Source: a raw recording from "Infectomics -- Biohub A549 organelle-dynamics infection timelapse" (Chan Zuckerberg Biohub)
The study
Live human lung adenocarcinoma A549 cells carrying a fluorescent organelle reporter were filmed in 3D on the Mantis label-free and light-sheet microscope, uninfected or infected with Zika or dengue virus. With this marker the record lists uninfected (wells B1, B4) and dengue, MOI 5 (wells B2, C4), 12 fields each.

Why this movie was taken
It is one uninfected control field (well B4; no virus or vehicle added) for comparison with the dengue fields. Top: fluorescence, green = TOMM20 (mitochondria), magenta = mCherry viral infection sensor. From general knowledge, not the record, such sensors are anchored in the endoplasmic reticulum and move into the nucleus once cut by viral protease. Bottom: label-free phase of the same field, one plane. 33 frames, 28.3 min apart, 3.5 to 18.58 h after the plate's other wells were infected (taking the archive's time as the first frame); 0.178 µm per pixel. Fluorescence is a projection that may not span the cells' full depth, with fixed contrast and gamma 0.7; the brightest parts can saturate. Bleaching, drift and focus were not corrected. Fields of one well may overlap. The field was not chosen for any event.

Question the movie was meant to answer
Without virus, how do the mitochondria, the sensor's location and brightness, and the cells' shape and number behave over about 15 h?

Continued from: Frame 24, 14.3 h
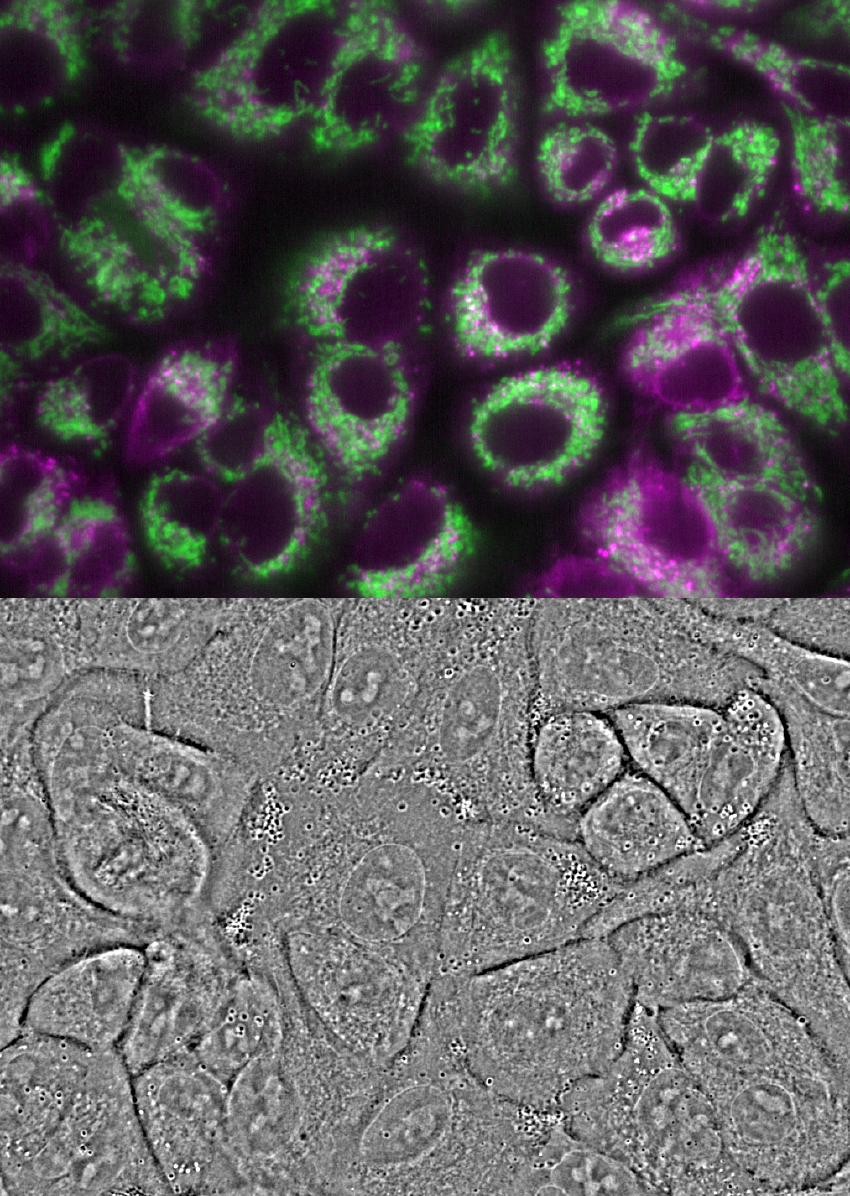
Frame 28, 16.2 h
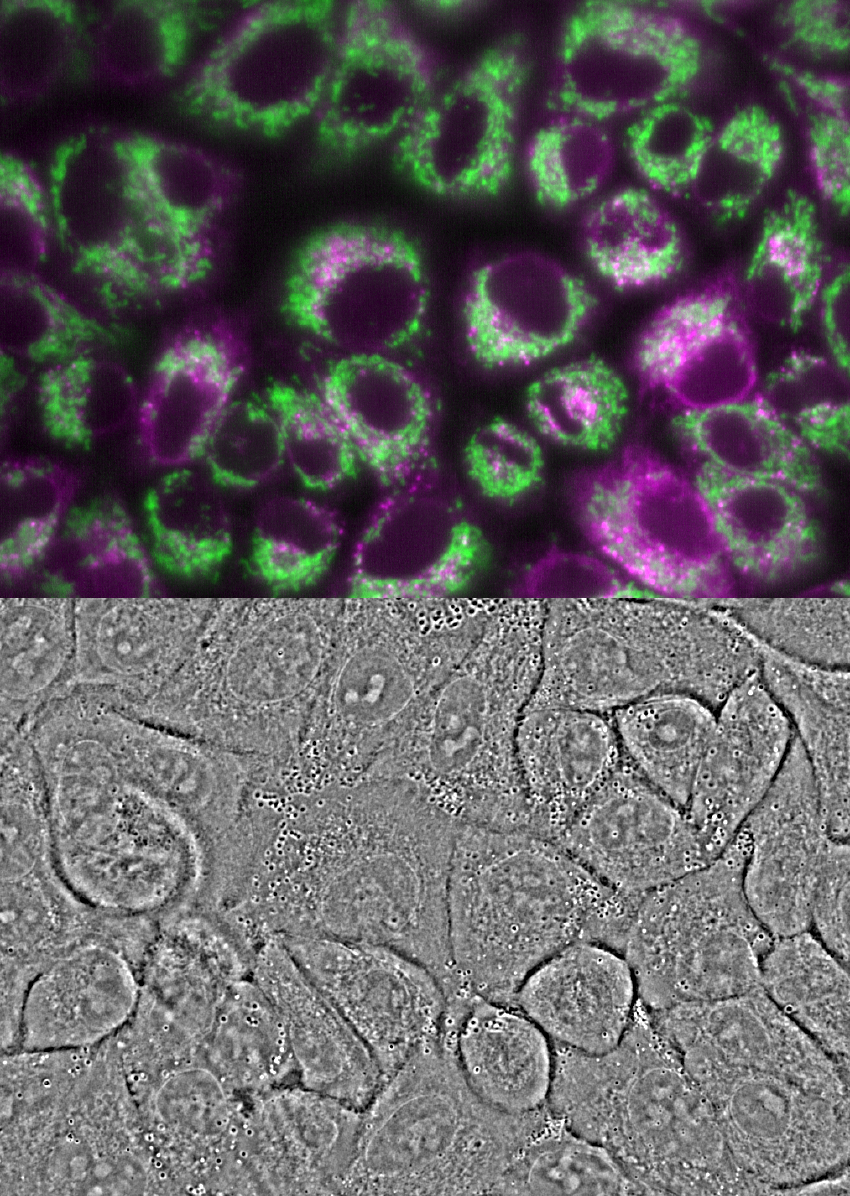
The uninfected sheet is dividing repeatedly, with three more divisions. Beside the upper bright-sensor cell, a neighbour with ringed mitochondria at 14.3 h has TOMM20 scattered around a dark slit by 14.8 h, probably the metaphase plate, and is two daughters by 15.3 h. The large ringed cell near the centre keeps its layout until 15.3 h, though thinned on one side, rounds by 15.8 h and has divided by 16.2 h, so a stable ring can be dismantled and shared out within an hour. At the lower left, a large flat cell loses its distinct nuclear outline by 15.3 h. At 15.8 h its TOMM20 forms a dumbbell inside a ragged cortex, as in cytokinesis, and by 16.2 h two daughters have nuclei.

In the first two divisions one daughter receives most of the clustered sensor, on the side of its chromosomes away from its sister, as at 14.3 h. Lysosomes gathered near a spindle pole could explain this. The earlier inherited cluster then spreads into puncta as its cell flattens.

The upper-left thread is gone by 14.8 h, probably cut. Both bright cells' nuclei stay dimmer than their cytoplasm, the lower one hazier.

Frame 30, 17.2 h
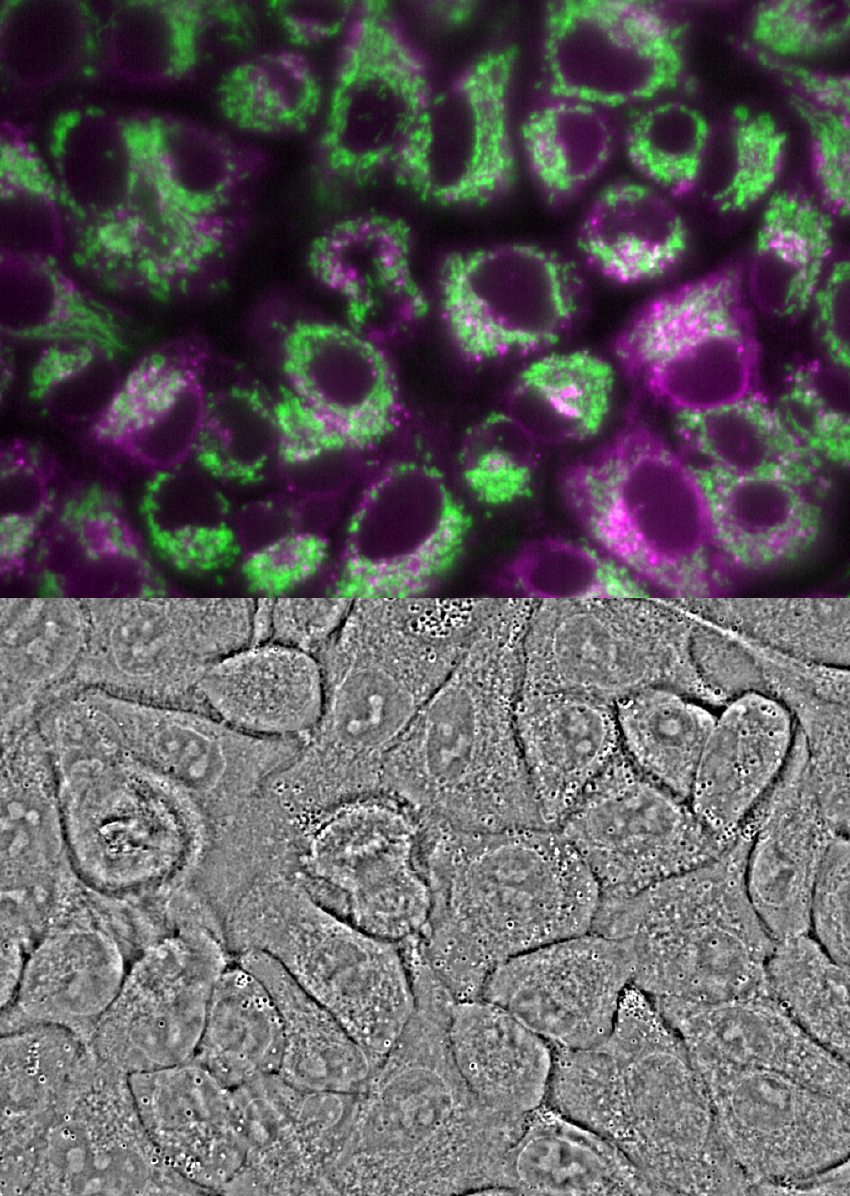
The uninfected sheet keeps dividing. At the upper left, a ringed cell scatters its mitochondria and becomes a sphere by 16.7 h; by 17.2 h two compact cells share its place, one at the field's top edge, so it has probably divided.

The large central cell with the mitochondrial crescent also rounds up by 16.7 h, with sensor puncta moving into its cleared centre, as expected if the nuclear envelope has broken down. By 17.2 h it is ragged and waisted, with TOMM20 curved around a dark region and reaching into a smaller lobe. This could be cytokinesis with a blebbing cortex, but cell death remains possible.

The pair that divided by 16.2 h is flattening. Each daughter gathers mitochondria away from its sister, and the sensor cluster stays between nucleus and mitochondria, in mirror layout again. In the daughter that inherited sensor at 13.9 h, the spread puncta regather beside the nucleus, so clusters can disperse and re-form.

The lower bright cell's nucleus darkens to about 0.3 of its sensor-rich cytoplasm by 17.2 h, close to the upper cell's steady value, favouring overlying ER over nuclear sensor. The streaked body's core looks more condensed, perhaps an engulfed cell degrading.

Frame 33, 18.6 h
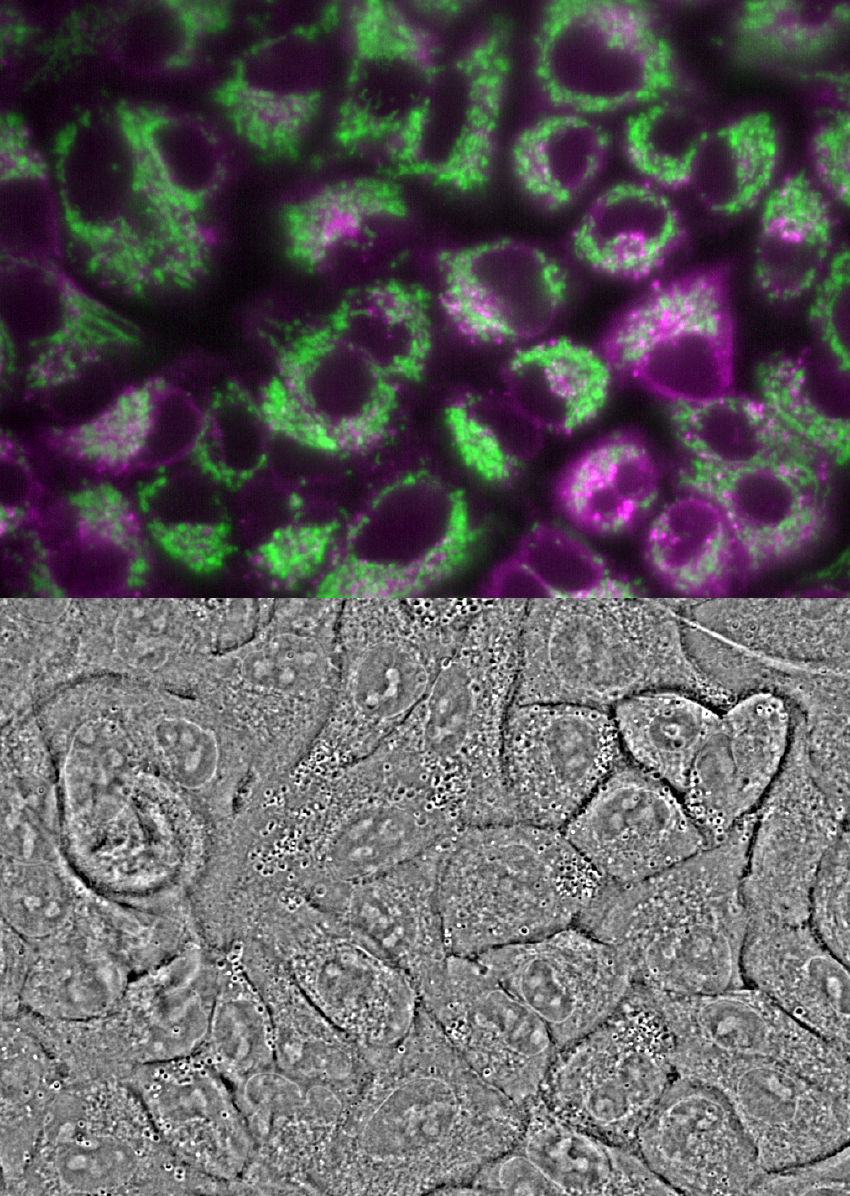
The uninfected sheet ends the movie still dividing. The ragged central cell was in cytokinesis, which settles the doubt at 17.2 h: two unequal-looking daughters with ringed mitochondria lie in its place by 17.6 h and flatten quickly. By 18.6 h the upper one has a nucleus with nucleoli and a mitochondrial cap around clustered sensor. The upper-left division is confirmed too, as the daughter inside the field has re-formed a nucleus with nucleoli.

The lower bright-sensor cell also divides, rounding up by 17.6 h and becoming two cells by 18.1 h. Sensor is excluded from a dark central region, probably the chromosomes, then forms bright patches in both daughters, larger in the upper one, that begin to spread by 18.6 h. This fits membrane-held sensor better than free protein, and further favours overlying ER for the earlier nuclear haze.

The streaked body's core loosens again, weakening my suggestion of progressive degradation. Over 15 h, I see repeated divisions, reversible mitochondrial rearrangement, no clear cell death and no sustained, convincing movement of sensor into nuclei.

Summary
Uninfected A549 cells kept proliferating in a crowded, shifting sheet from 3.5 to 18.6 h. In interphase, each cell holds its TOMM20-marked mitochondria around the nucleus as a ring, crescent or cap, probably through microtubules. These layouts lasted hours but were reversible: one central cell went from a crescent (3.5 h) to a knot over the nucleus (6.3 h), a cap (9.2 h) and a thin ring (11.0 h). Another cell carried nucleus and mitochondria about 34 µm past its neighbours by 7.3 h.

Mitosis caused the largest changes. Cells rounded up, scattered their mitochondria around a membrane-poor chromosome region, split usually within one or two frame intervals, and passed mitochondria to both daughters, which regathered them around new nuclei. I count twelve divisions, completed between 4.4 and 18.1 h. Seven came after 12.0 h, but one field cannot establish an accelerating rate.

One thread, probably an intercellular bridge, joined sisters for over two hours before disappearing by 14.8 h. The sensor stayed mainly cytoplasmic and unequal between cells, consistent with ER anchoring. I saw no clear death.

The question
The movie largely answers it. Mitochondria held perinuclear layouts apart from reversible shifts and mitosis (3.5, 7.3, 11.0, 16.2 h). Visible nuclei rose from about 30 to about 40, mostly through division, although cells also cross the field edges; cells became more compact where they crowded. Sensor showed no sustained, convincing nuclear entry. In the two brightest cells, signal over the nucleus stayed at about 0.25-0.5 of the sensor-rich cytoplasm until 17.2 h, probably overlying ER, since sensor rimmed the nuclei and was excluded from the chromosome region when one divided (17.6-18.1 h); projection leaves this unproven. In one dengue field, by contrast, most nuclei had filled with sensor by 14.8 h, reaching about the level of the brightest cytoplasm by the end. A similar published ER-anchored reporter also showed no nuclear rise in uninfected cells [PMC9640912]. Field-average sensor had no net trend, and TOMM20 fell about 12%, which bleaching, focus or biology could explain; a second field of the well showed no such fall.

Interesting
1. Clustered sensor went mostly to one daughter in four divisions (10.1, 13.9, 15.3, 16.2 h). That daughter held about 85-100% of the brightest sensor but only about 60-65% of the total. One cluster gathered before mitosis, spread by 15.8 h and regathered by 17.2 h. Lysosomes or aggregates near one spindle pole could explain this: aggresomes stay with one pole and pass to one daughter in other human cells [PMC1750924], and lysosomes are inherited unequally in human neural stem cells [PMC8836802]. I am fairly confident of the asymmetry, but not of its cause. Lysosome and centrosome markers, with sensor measured per daughter in full 3D, would test it.

2. A round, streaked body lay within a flat cell's outline from about 9 h to the end. A dense TOMM20 bundle on its coarse streaks faded after 4.4 h and returned from 9.6 to about 13 h; a second striated zone carried a smooth haze with little sensor. Of the two nuclei beside it late on, one belongs to a daughter of the 12.0 h division, so they do not show a binucleate host. A fibrous inclusion, an engulfed cell or overlapping cells could explain it. Confidence is low. Membrane and DNA labels with 3D sections, plus a check for autofluorescence, would distinguish these.

3. Some sisters gathered mitochondria on opposite outer sides (12.5, 17.2 h). Polarity inherited from the spindle, with centrosomes facing away from the sister, could produce this. Confidence is moderate. Tracking centrosomes and scoring many pairs, with and without brief microtubule depolymerization after division, would test it.

